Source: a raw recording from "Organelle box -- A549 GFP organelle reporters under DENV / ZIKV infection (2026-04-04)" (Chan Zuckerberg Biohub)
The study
Live A549 human lung adenocarcinoma cells, each well carrying one GFP-tagged organelle marker, were imaged in 3D every 6 h on a spinning-disk confocal, either uninfected or infected with Dengue or Zika virus. For this marker there is one well per condition: 8 uninfected fields (A4), 9 Dengue (A5) and 9 Zika (A6).

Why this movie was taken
It is one uninfected control field from well A4, for comparison with the infected wells; it was not chosen for what it shows and may be uneventful. Left: GFP-tagged PNPLA2, a lipid-droplet marker, as a maximum projection that may not span the cells' whole depth, reduced in size, with gamma 0.7 and fixed contrast; the brightest parts can saturate. Right: label-free phase reconstructed from brightfield, one plane of the same field. 0.352 µm per pixel. Only five frames, at 0, 6, 12, 18 and 24 h after the first; cells can move, divide or detach unseen between them. Filming began a few hours after virus was added to the infected wells. Bleaching, drift and focus are uncorrected. Fields of one well may overlap and are not independent replicates. Machine-predicted nucleus and membrane channels are not shown.

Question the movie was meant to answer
How do the PNPLA2 signal and the cells' appearance in phase behave over 24 h without infection, as a baseline for the infected wells?

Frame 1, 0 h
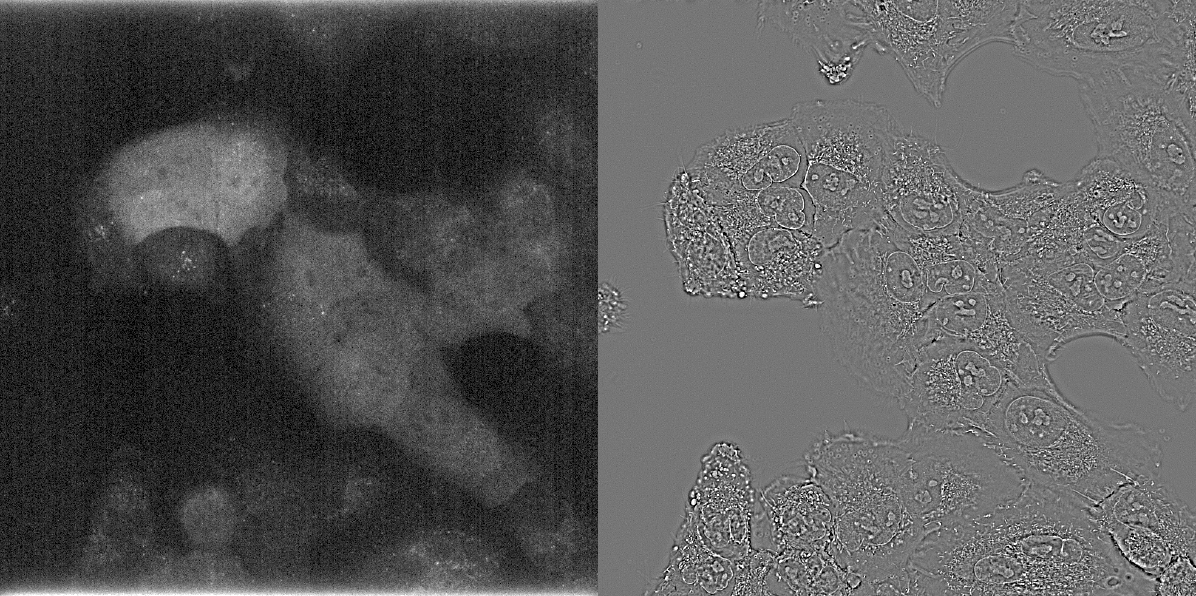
PNPLA2, also called ATGL, is the lipase that starts fat breakdown: on the lipid-droplet surface it cuts triacylglycerol to diacylglycerol, releasing a fatty acid for membranes or mitochondrial oxidation. In other cells, ABHD5 activates it and G0S2 restrains it, and related lipases tagged with GFP are found in both droplet and cytoplasmic pools [PMC3669214]. Dengue and Zika are known to draw on host droplets and lipids [PMC3185800, PMC9667116], so this field asks how the marker and the A549 cells behave when no virus is present.

At the start, most of the tagged PNPLA2 is not visibly on droplets. The brightest cells, a cluster of neighbours at the sheet's edge, carry it as a diffuse haze through cytoplasm and nucleus, with small dark spots that roughly match nucleoli in phase. Several dimmer cells instead show bright perinuclear puncta: one tucked beneath the cluster, a compact cell on its outer flank, and a very large cell with two nuclei deeper in the sheet. These are probably lipase-coated droplets, though without a lipid dye other vesicles remain possible. Expression differs sharply between neighbours, so droplet recruitment cannot be judged from brightness alone.

The cells form flat, joined islands, with about a third of the field still open substrate. Nuclei are large with prominent nucleoli, and some, including those of two bright cells, are lobed or indented. Cytoplasm is granular around the nucleus, while a few cells at free edges are more compact and coarsely granular.

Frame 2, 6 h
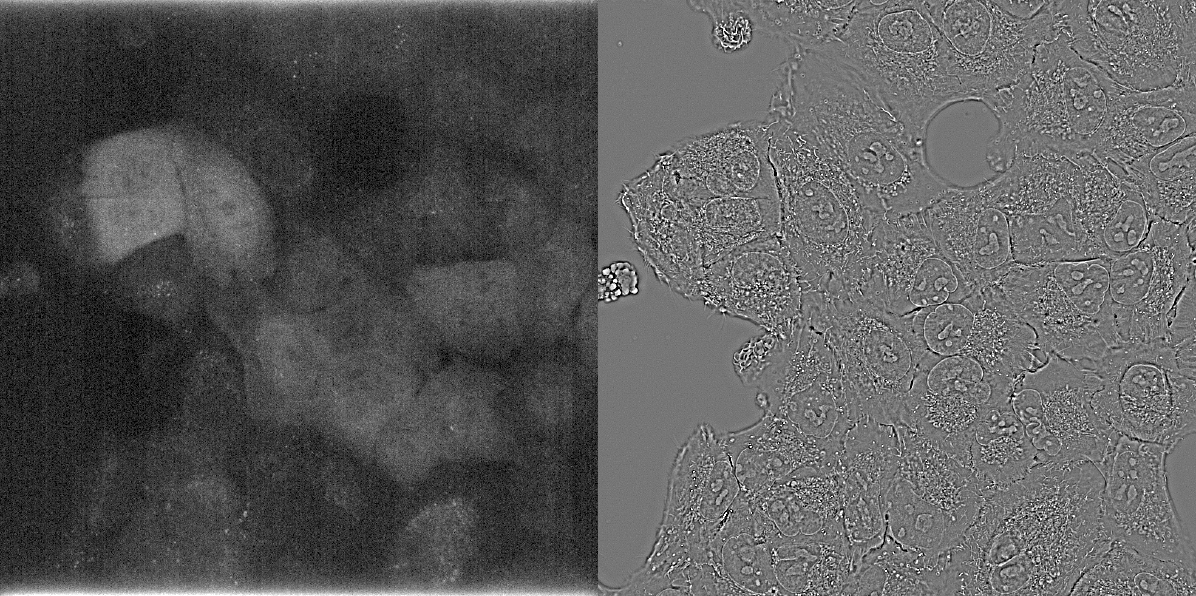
The A549 cells are closing the sheet. Over six hours the separate islands have joined and open substrate has fallen from about a third to a seventh of the field. One inlet has been bridged off and has shrunk to a nearly round hole bordered by flat cells, and another gap has mostly filled, leaving a remnant at the border of the view. Spreading and crawling into free space probably did most of this. More nuclei now occupy the field, but without a visible mitosis I cannot separate division from cells moving in. Several compact, coarsely granular edge cells now lie flatter, suggesting that their earlier look was partly incomplete spreading. A few small, vesicle-filled bodies sit at or beyond the edge, possibly dying cells.

PNPLA2 changes far less than the sheet does. The bright group persists as three cells, still diffuse through nucleus and cytoplasm, as one member shifts and elongates. The dim neighbour and the compact flank cell still carry their puncta, so this difference between cells outlasts their rearrangement. The bright cells look slightly dimmer, by roughly a tenth, but bleaching, focus or thinning could explain that without protein loss. There is no clear field-wide recruitment to droplets.

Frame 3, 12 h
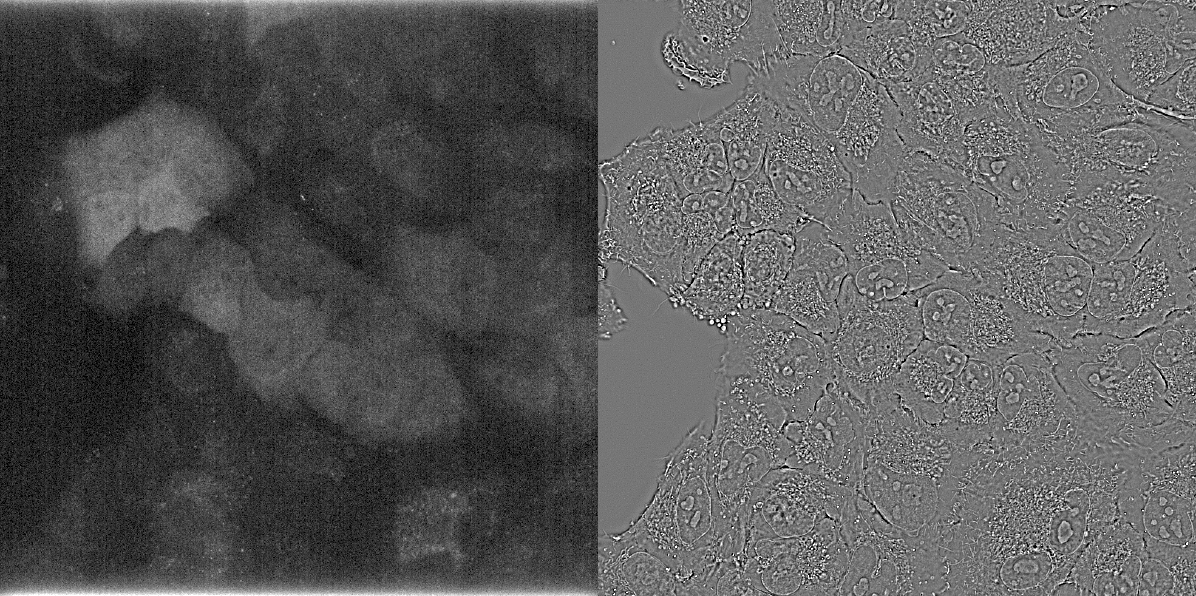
The A549 cells have nearly finished sealing the internal hole: cells now fill almost all of it, with only a small smooth patch nearby that could be a remnant or thin lamella. The outer margin also creeps into free substrate. Crowding is probably helped by proliferation. Where two bright cells, each with one nucleus, lay side by side, phase now shows about four smaller nuclei, and a new straight border splits the lower bright cell. This fits division between frames with PNPLA2 inherited by both daughters, though no mitosis was caught, some nuclei here were already lobed, and rearrangement could contribute. The third bright cell, on the inner side, is still bright but now dimmer than the lower pair.

Two compact cells now occupy the place of the dim, puncta-bearing neighbour, and may be its daughters. Its perinuclear puncta are no longer clear; droplet consumption, lipase release, dispersal at division or a focus change could each explain that. The cell on the outer flank and the very large cell deeper in the sheet still carry puncta, so the change is not shared. PNPLA2 remains mostly diffuse, and without infection the sheet keeps growing without field-wide droplet recruitment.

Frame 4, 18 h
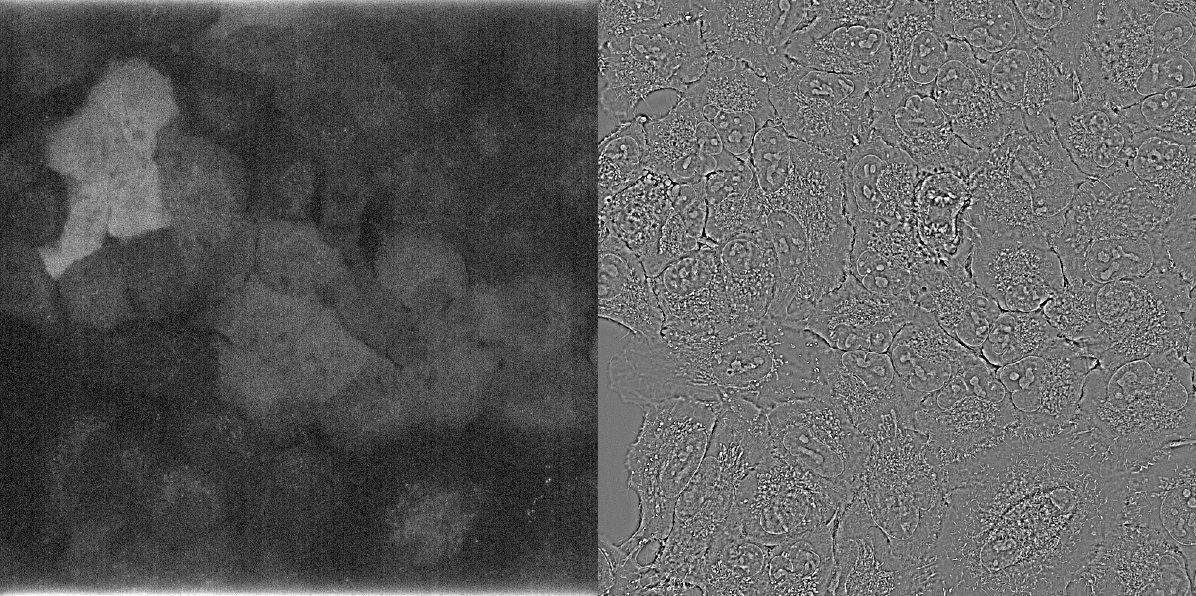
An A549 cell is caught dividing. Inside the sheet, one compact, dark-rimmed cell is elongated and pinched on one side, with two granular bands about 10 µm apart facing each other and clear cytoplasm between them. These look like separating chromosome sets in late anaphase or telophase, so proliferation is adding cells to the sheet. A dying cell is less likely, because fragments would not normally form two matched bands.

The cells have also taken over most of the remaining outer substrate, and the sheet is nearly confluent. At the largest opening left, one cell spreads a broad, smooth lamella into free space, which points to crawling and spreading as part of the closure. The bright group, once at the edge, now has dim neighbours on its outer side. Its lower cells are narrower, and one is drawn into a tail between neighbours, as expected when cells rearrange under crowding.

PNPLA2 remains diffuse in the four brightest cells, with nucleolus-sized dark spots, and is somewhat brighter than at 12 h, so steady bleaching or protein loss does not dominate; thicker cells could raise the projected signal. The third original member is probably the broad cell on their inner side, now only about half as bright as they are; spreading thinner or losing protein could explain this. The very large cell keeps a granular perinuclear signal, though hazier than before.

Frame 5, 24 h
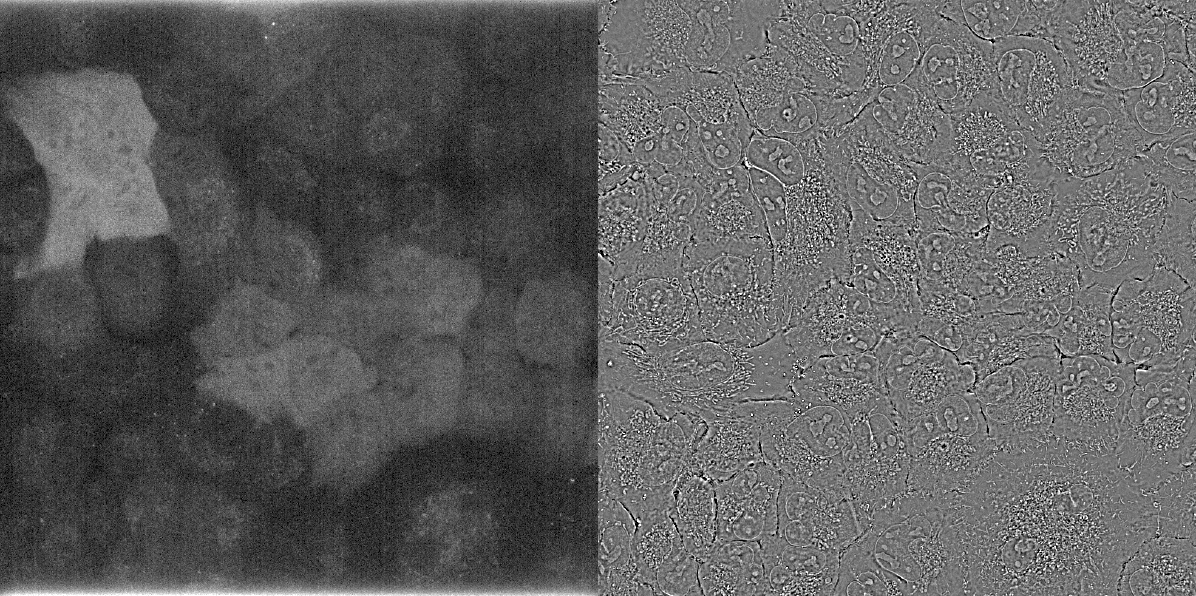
The A549 cells have now closed the sheet: the last substrate opening is filled, and the cell that held a broad lamella there is bordered by neighbours. Crawling probably finished this closure, with proliferation supplying cells. Where the cell was dividing, flat cells with re-formed interphase nuclei now lie, without obvious debris, which fits completed division. One nucleus there is dumbbell-shaped, two lobes joined by a narrow neck; it could be one lobed nucleus or daughters' nuclei that have not fully parted. Six hours of unseen movement leave the pairing uncertain.

PNPLA2 remains mainly diffuse in the bright group, at similar or slightly higher brightness over a wider area, with nucleolus-sized dark spots now clearer, perhaps because the cells lie flatter or in better focus. Growth is therefore not simply diluting the protein away in these cells, although the field's background also rose. The broad cell on their inner side, probably once as bright, is now close to its dim neighbours and shows faint fine puncta. The very large cell still carries perinuclear puncta, and another dim cell near the bright group shows a small perinuclear crescent of them. This may be local droplet recruitment, or merely a focus change.

The uninfected baseline is therefore a filling sheet with uneven expression, mostly diffuse PNPLA2 and puncta in a few cells. Viral comparisons must allow for this crowding and heterogeneity.

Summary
PNPLA2 starts triacylglycerol breakdown on lipid droplets, so its location reflects how much lipase is on droplets versus in other pools; its brightness alone does not report lipolysis. Here uninfected A549 cells grew from islands (0 h) into a joined sheet with one round internal hole (6 h), largely sealed that hole (12 h), sent a broad lamella into the largest remaining opening (18 h) and closed it (24 h). Open substrate fell from about 36% to 15%, 8%, 2% and almost none. Spreading and crawling are supported by the flat edge cells and lamella. Division is supported by one cell at 18 h with two separated chromosome sets and, less directly, by more, smaller nuclei in the bright group. Tagged PNPLA2 stayed mostly diffuse through cytoplasm and nucleus, sparing nucleolus-sized spots. Two bright cells probably became four, all still bright, fitting inheritance by daughters, whereas a third bright cell probably faded towards its dim neighbours by 24 h. Perinuclear puncta, probably lipase-coated droplets, were clear in only some dim cells: one neighbour of the bright group lost clear puncta by 12 h, a flank cell kept them at least that long, another cell showed a crescent at 24 h, and one very large cell carried them throughout, though hazily at 18 h.

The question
The movie answers it partly. All five frames show that, without infection, PNPLA2 remains mainly diffuse and very uneven between cells, with no field-wide shift to puncta; bright spots, if anything, become sparser per area of sheet. Phase shows the sheet filling from 0 to 24 h, with nuclei, nucleoli and granular cytoplasm largely preserved, a few compact or vesicle-filled bodies, and no widespread death. Three other fields of this well also fill, though to different extents, leaving about 2 to 14% open at 24 h. Infected wells should therefore be compared at matched crowding and expression. The movie cannot measure lipase activity or droplet content, follow daughters or puncta turnover between frames, or separate small brightness changes from bleaching, focus and thickness. One field from one well cannot set normal variability.

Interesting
First, the very large puncta-bearing cell has at least two nuclei in phase in all five frames and never visibly divides, though its neighbours become more numerous. It may be polyploid or senescent and retain droplets. I am fairly sure of its size, nuclei and persistence, not of the cause. DNA, membrane, lipid-dye and senescence staining would test this.

Second, PNPLA2 signal fills nuclei in bright cells. The full fusion should be too large for easy passive entry, so this could be cleaved GFP, regulated import or light from overlying cytoplasm. Nucleolus-sized gaps favour real nuclear signal; confidence is moderate. Optical sections, a GFP blot and PNPLA2 antibody staining would separate these.

Third, nearly every cell has abundant perinuclear granules in phase, but few show PNPLA2 puncta. Most granules may be lysosomes, lamellar bodies, mitochondria or lipase-poor droplets. The mismatch is clear, its cause unknown. Neutral-lipid and organelle dyes would identify them, and oleate loading would test recruitment.

